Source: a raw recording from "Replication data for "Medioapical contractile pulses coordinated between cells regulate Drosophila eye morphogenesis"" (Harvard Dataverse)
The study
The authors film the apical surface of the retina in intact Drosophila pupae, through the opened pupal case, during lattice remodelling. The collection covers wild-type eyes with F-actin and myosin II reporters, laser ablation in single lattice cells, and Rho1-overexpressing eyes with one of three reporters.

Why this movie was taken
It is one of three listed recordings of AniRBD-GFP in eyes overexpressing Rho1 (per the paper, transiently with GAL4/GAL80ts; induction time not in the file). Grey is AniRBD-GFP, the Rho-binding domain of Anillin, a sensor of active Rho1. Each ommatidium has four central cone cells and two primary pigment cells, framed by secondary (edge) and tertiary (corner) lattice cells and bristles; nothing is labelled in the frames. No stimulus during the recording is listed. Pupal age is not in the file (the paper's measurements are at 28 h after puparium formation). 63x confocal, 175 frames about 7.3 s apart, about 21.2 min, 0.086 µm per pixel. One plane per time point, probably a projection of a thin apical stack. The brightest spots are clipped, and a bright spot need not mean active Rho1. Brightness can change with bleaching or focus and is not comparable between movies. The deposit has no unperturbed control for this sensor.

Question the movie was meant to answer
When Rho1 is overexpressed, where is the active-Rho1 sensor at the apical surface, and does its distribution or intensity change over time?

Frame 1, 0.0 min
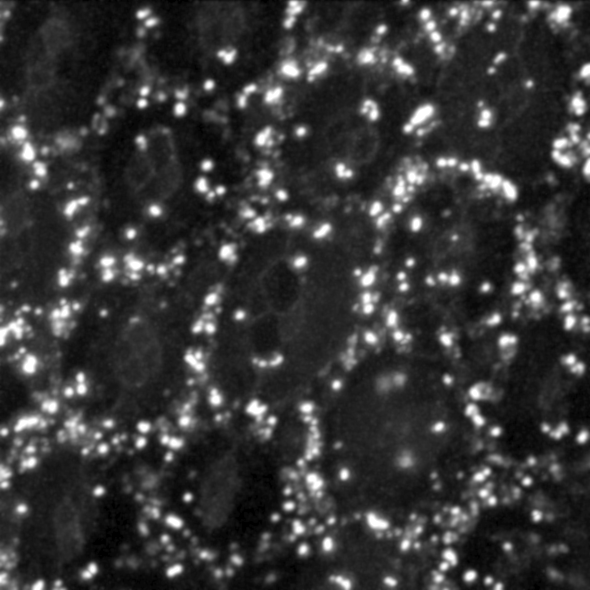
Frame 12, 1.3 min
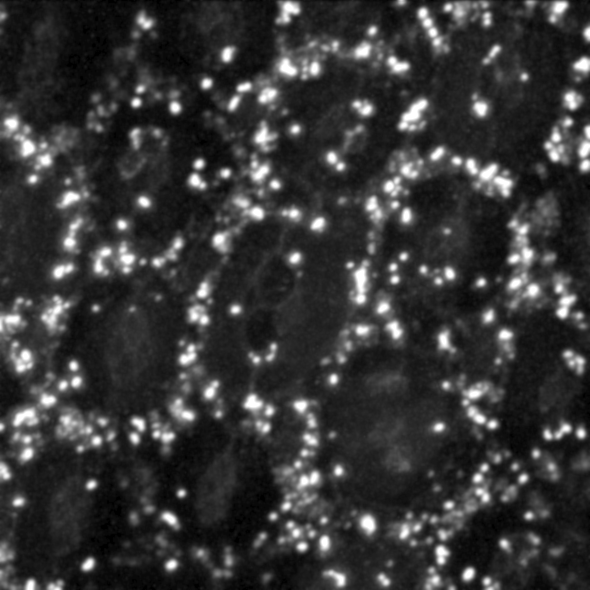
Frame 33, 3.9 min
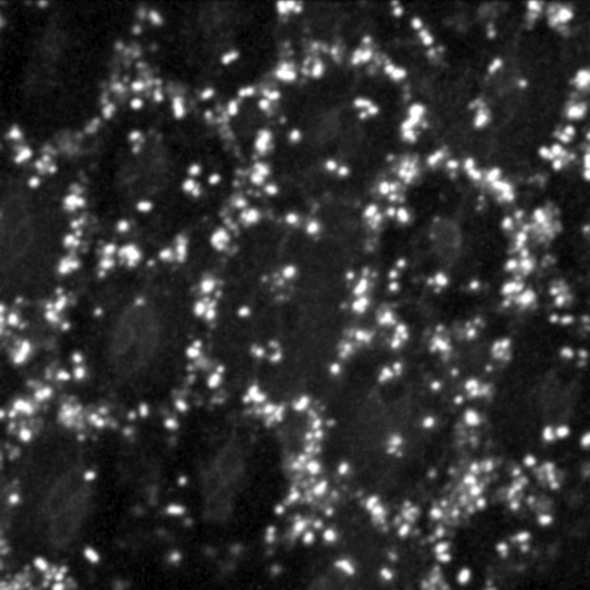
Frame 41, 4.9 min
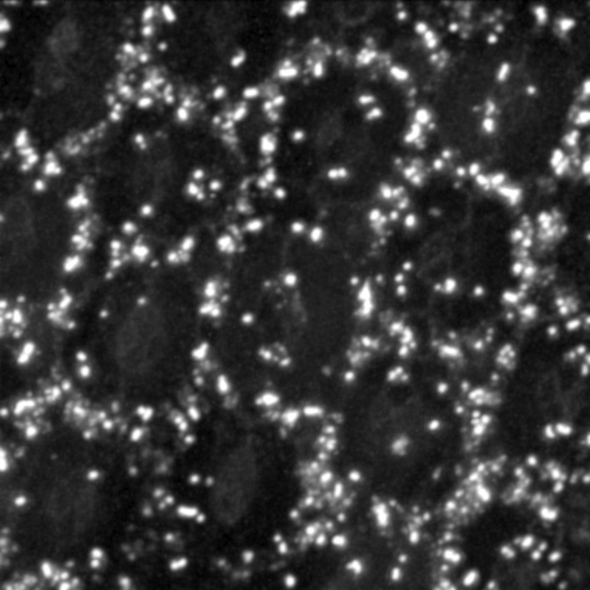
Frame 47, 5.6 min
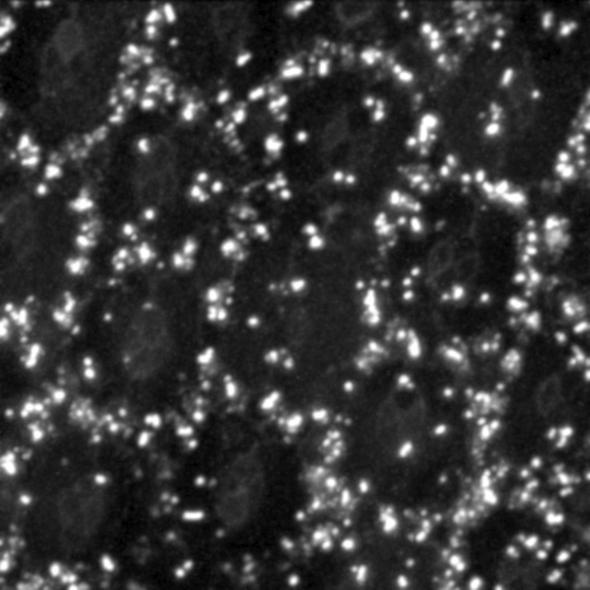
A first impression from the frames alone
Cone cells close one at a time: a sensor-lined border brightens, narrows and ends as a bar or granules. Seen: in at least six ommatidia one cone cell border brightens and usually closes over one to two minutes while the adjoining cone cells stay faint or open. Examples are the upper ommatidium at 0.2-1.3 and 20.0-21.2 min, upper-right at 8.4-10.6 min and lower-left at 13.3-15.7 min. Bodies beside the closing loop often keep their position and brightness. Established: active Rho1 can recruit myosin II through Rok and shrink apices. Inference: these may be cell-autonomous apical Rho1 pulses in cone cells, whereas the study focuses on lattice cells. Rounded cone cell apices crossing the imaged layer could give the same look.

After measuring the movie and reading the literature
Single cone cells close with a bright rim
In fly eyes given extra Rho1, the outline of a single cone cell repeatedly brightens with an active-Rho1 sensor and closes, typically in about a minute, while the wider field stays unchanged; in 10 of 13 traced cases the cell's interior had looked dark beforehand.

Cone cells, which form the lens, sit in fours at the centre of each ommatidium. The first reader noticed that, in an eye overexpressing Rho1, the outline of one cone cell brightens with the active-Rho1 sensor and closes while its neighbours do not. Neither cause nor mechanism could be tested: the deposit has no z-stack, membrane or myosin label in these movies, and no normal eye with this sensor.

What is seen is clear. Five of the six named ommatidia show it; the lower-left one is doubtful. I traced thirteen events, chosen by eye, in three movies. In all thirteen the border brightened, by 2.0-4.6 fold, as the traced area fell 1.7-4.4 fold, typically in 74 s. Total rim signal also rose, by a median of 2.9 fold. Quiet cells never gave a border rise above 1.5 fold, though they had been chosen for being quiet. Field sharpness stayed within 5%. Both sister movies show closures, and two of six quartets viewed in Eye_3 show none.

The first reading missed an earlier phase. In 10 of 13 events the cell's interior was darker than its surroundings 1-3.5 min before the peak. The opening was seen to form in four; most others were already open or had too little history. Two events, U1 and UR, did not fit, and U2 was marginal. In three quartets with their own flat measure, the ring exceeded the average flat cell by 1.4-2.5 fold.

A sensor-poor opening followed by a sensor-rich rim that closes resembles blebs, where cortex is missing at first and then assembles and retracts the membrane, and cultured cells where Rho is active only in retraction. I favour that reading at about 45%. Several measurements go against it: half-times do not place rim gain before shrinkage, one opening lasted about 8 min, one dark opening in a quiet quartet passed without closure, and one opening began at a whole-field jump.

Two rivals remain. Ordinary apical contraction is plausible, because cone cells are known to have pulsing medial myosin. The projection itself could also have produced the look: a rounded apex moving through a thin imaged layer gives a dark centre, a shrinking loop and a bright end. Granules that stay for minutes argue against geometry alone, but only z-stacks can settle it.

The dataset record does not describe these events, but the paper could not be opened. Nothing here says that normal cone cells do this; the claim covers only Rho1-overexpressing eyes.

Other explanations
1. Medioapical Rho1/myosin contraction of the apex, the reader's view (30%). For: minute timescale, single cells, medial granules, pulsing medial myosin known in cone cells; fits UR and U1, which lack the dark phase. Against: near-complete closure of the loop; dark interior first in 10 of 13. A junction marker is needed and cannot be had here.
2. Geometry: a rounded apex moving through the imaged layer (20%). For: one plane per time point, probably a projection of a thin stack; it predicts a dark interior, a shrinking loop and bright tangential membrane. Against: granules that stay for minutes; sharp unchanged surroundings. Rising total signal weighs only weakly against it, since tangential membrane can also brighten.
3. Sensor clumping without a Rho1 pulse (5%). For: the sensor aggregates when Rho1 is overexpressed. Against: a smooth rim comes before granules in most clear events. Needs a binding-dead sensor.
4. Whole-field focus or brightness change: rejected for the closures; not rejected for the start of B's opening.

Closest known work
PMC8180261 (passages opened), nearest: pulsatile apical-medial myosin meshworks in fly cone cells, live. Same: cone cells, apical pulses. Different: no Rho1 excess, Rho sensor, rim closure or dark opening in the passages read. What is left as new is the sensor-lined closure and the dark phase before it, under Rho1 overexpression.
PMC5443664 (passages opened): myosin sets cone cell apical area; an active-Rho1 sensor gave no significant variation among contacts (data not shown). Steady state, no cycle.
PMC3989058 (passages opened): blebs first lack F-actin, then assemble a cortex whose contraction can retract them. Similar order, other cells.
PMC11378911 (passages opened): Rho absent in protrusions, active in retractions; cultured endothelial cells.
PMC4632591 (abstract only): model of bleb retraction.
Searches on cone cell pulses and fly apical blebs found no such cycle.

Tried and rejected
Area alone as detector: fails without a visible rim. Rim gain before shrinkage: not supported by half-times, mixed by onsets. A dark opening before every closure: rejected, 10 of 13. Every dark opening ends in a closure: rejected by q430. Strict one-at-a-time closure: rejected. Whole-field focus as cause of closures: rejected. Period: not testable in 21 min. Source preprint: not found.

